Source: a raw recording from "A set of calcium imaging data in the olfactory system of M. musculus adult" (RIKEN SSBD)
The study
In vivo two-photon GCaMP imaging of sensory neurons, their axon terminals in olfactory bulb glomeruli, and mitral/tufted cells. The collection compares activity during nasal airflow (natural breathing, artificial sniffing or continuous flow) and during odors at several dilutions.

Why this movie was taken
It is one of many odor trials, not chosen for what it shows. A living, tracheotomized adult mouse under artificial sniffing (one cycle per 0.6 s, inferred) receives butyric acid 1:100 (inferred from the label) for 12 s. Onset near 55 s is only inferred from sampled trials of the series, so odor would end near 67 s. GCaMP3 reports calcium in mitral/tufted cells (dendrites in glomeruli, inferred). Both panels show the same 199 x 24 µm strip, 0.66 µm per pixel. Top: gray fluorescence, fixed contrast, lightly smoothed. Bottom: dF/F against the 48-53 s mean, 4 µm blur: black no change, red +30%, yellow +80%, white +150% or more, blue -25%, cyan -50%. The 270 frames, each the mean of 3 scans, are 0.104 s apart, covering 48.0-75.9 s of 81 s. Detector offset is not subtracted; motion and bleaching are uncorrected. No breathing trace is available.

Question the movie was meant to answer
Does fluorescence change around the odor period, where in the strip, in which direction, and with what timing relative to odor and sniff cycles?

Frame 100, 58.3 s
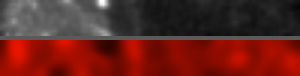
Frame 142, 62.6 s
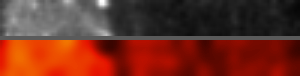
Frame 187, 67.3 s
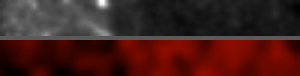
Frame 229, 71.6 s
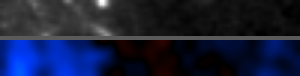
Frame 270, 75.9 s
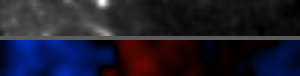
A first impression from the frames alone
After the odor, one glomerulus's output cells drop below their pre-odor calcium level, nearly lose the sniff rhythm, then regain it. Seen: after the 67.0 s pulse the neuropil falls through baseline and stays about 19% below it. Its sniff swing nearly vanishes, and small pulses return from about 72.4 s. Tissue a few micrometres beyond the border does not follow. The same undershoot was noted in three other trials. Inference: odor stimulation temporarily uncouples this glomerulus from airflow drive. Candidates are sensory neurons whose odor and mechanical responses share one adapted transduction pathway, lingering interneuron inhibition, or reduced output-cell excitability. Shared adaptation would be the most informative, because the odor would switch off the mechanical response of the same axons.

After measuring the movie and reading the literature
Odor briefly silences a glomerulus's response to airflow
In all four trials of one odor in one mouse, a single odor-processing unit of the olfactory bulb nearly stopped following the rhythm of air through the nose for about five seconds after the odor while dim tissue beside it kept following, and losing that rhythm can account for most or all of its fall below the pre-odor calcium level.

What would identify the cause was not available: no blank-air, axon-terminal, other-odor or drug movie. The claim is therefore limited to what was counted: one glomerulus, one mouse, one odor, four of four trials.

Even without odor, air moving through the nose makes many glomeruli pulse. Here the output dendrites of one glomerulus (cell type inferred from the record) pulse at 1.66 Hz, about twice as strongly during butyric acid, and then almost stop. In the main movie the swing falls from 0.068 to 0.004-0.006, and the mean settles 31% lower in the gray panel, or 19% in the dF/F panel without offset subtraction. At 68.6-71.5 s the swing is 4-10% of pre-odor, above noise in three of four trials. It regrows to about half by 76 s.

The strip carries its own control. Dim tissue just beyond the border keeps 74-99% of its rhythm in all four trials, so the nose was still being ventilated. The control is imperfect: the far strip loses 13-26% of its swing. The image is steadier after odor than before. Averaging three scans cannot hide a 0.6 s rhythm in one region and spare its neighbour.

The first reader described the drop and the lost rhythm as separate facts. They are probably mostly one. With the decay measured after odor, about 0.3 s, calcium never reaches its floor between sniffs. Extrapolation predicts 0.144-0.168; the observed levels are 0.163-0.173, and simulation shows the method errs toward too high a floor. Patches that pulsed most before odor drop most. Against this, a decay of 0.2 s would leave about a fifth of the fall unexplained in all four trials, so added inhibition is not excluded.

Where drive is lost cannot be told from dendrites. Adapted or silenced sensory input is my first choice (about 55%), in line with reports that reduced glutamate often accompanies reduced mitral/tufted calcium and that prolonged odor lowers peripheral input. Inhibition, synaptic depression and lower excitability remain. The pre-odor rhythm is not proven mechanical: trace odor in the air would make this ordinary self-adaptation.

The nearest paper I opened already reports post-odor suppression of odor-excited glomeruli in mouse mitral/tufted dendrites, and leans toward circuit mechanisms. What remains unfound in print is the near-loss of sniff locking beside a still-pulsing neighbour, and its link to the undershoot. The probable source paper, Iwata et al. 2017, was not found as text and Connelly 2015 could not be opened; either may contain it. I score this as a repeatable new case of a known kind.

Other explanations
1. Airflow stops or falls after odor. Against: the neighbour keeps 74-99% of its swing at the same rate in 4 of 4 trials. A fall in drive may explain its 13-26% loss, not a 90-96% loss, unless this glomerulus has a steep flow threshold. About 4%.
2. Motion, focus or bleaching. Against: shifts below 0.05 px and correlation 0.99 after odor; sharp border; recovery within 5-8 s; full swing at the start of each trial. About 2%.
3. Bulb inhibition or lowered mitral/tufted excitability outlasting odor. For: the recording is postsynaptic; published post-odor suppression is read as partly circuit-driven; a short tau would leave extra drop. Against: none is required at the measured tau. About 30%.
4. Depression of sensory-axon synapses or presynaptic inhibition. Indistinguishable here; about 15%.
5. The pre-odor rhythm is chemical (trace butyric acid or room odor in the air), making this ordinary odor self-adaptation. Fits all the data; about 30%, overlapping with the peripheral explanation.
6. Indicator saturation or slow clearance. Against: the swing is larger during odor (0.127) than before; slow clearance would raise the floor. About 3%.

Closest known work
Nearest opened: PMC13066794 (passages; iScience 2026): mouse mitral/tufted dendrites in glomeruli, GCaMP6f; odor-excited glomeruli are suppressed after odor ends, for seconds and up to a minute with repeats. Same: cell compartment, sign, post-odor period. Differs: awake free breathing, population imaging; the retrieved passages report no loss of sniff locking, no airflow control and no test of the floor. It favours circuit mechanisms and says simple sensory adaptation cannot explain everything. It cites Patterson et al. 2013 on an odor afterimage (not opened). Left as new: the near-loss of sniff locking with a still-pulsing neighbour, and its link to the undershoot.

PMC8059884 (passages): suppressed mitral/tufted calcium often accompanies glutamate below baseline, pointing to reduced drive; no post-odor loss of airflow response in the passages.

PMC4585128 (passages): 30 s of odor reduces later odor responses, 70% at 1 min, recovered by 6 min; the title attributes it to reduced peripheral input. Differs: odor test pulses, longer time scale.

PMC13116878 (passages): airflow-responsive axons in about 50% and mitral dendrites in about 80% of glomeruli in the Iwata preparation; no post-odor silencing in passages.

PMC3027679 (passages) and PMC12506969 (passages): airflow entrains or activates the bulb. PMC3578271 (passages): OFF responses in juxtaglomerular cells. PMC8369031 (passages): adaptation review. None gave this result.

Not readable: Connelly 2015 (PMC4299258), Wu 2017 (PMC6596515); Grosmaitre 2007 not found. These are where shared mechanical and odor adaptation might already be shown.

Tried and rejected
Airflow failure: rejected by the neighbour's continuing rhythm, with the reservation that the far strip itself loses 13-26%. Motion and focus: rejected by registration. Repeated frames: none. Separate active suppression: not required at the measured tau, but would be required at tau 0.2 s, so not excluded. Display gamma as cause: with or without undoing it, the post-odor level lies below the troughs and the comparison behaves the same. Drop proportional to odor response: weaker and inconsistent (r -0.01 to 0.68) than with pre-odor swing (0.66-0.90). Complete abolition: a residual above noise remains in 3 of 4 trials. My first view that 19% was too small: withdrawn, since the dF/F panel decodes to -19.4%. Recovery starting at 72.4 s: replaced by gradual regrowth visible by about 70-72 s. Bright-cell trace: not used, because the cell touches the frame edge and moves before odor. Projection and averaging: each frame averages 3 scans at one plane, with no depth projection; the sniff frequency (1.66 Hz) is well below the sampling limit (4.8 Hz), and the same processing shows full swing before odor and in the neighbour, so it cannot produce a local, temporary loss. The excerpt ends at 75.9 s, before full recovery.

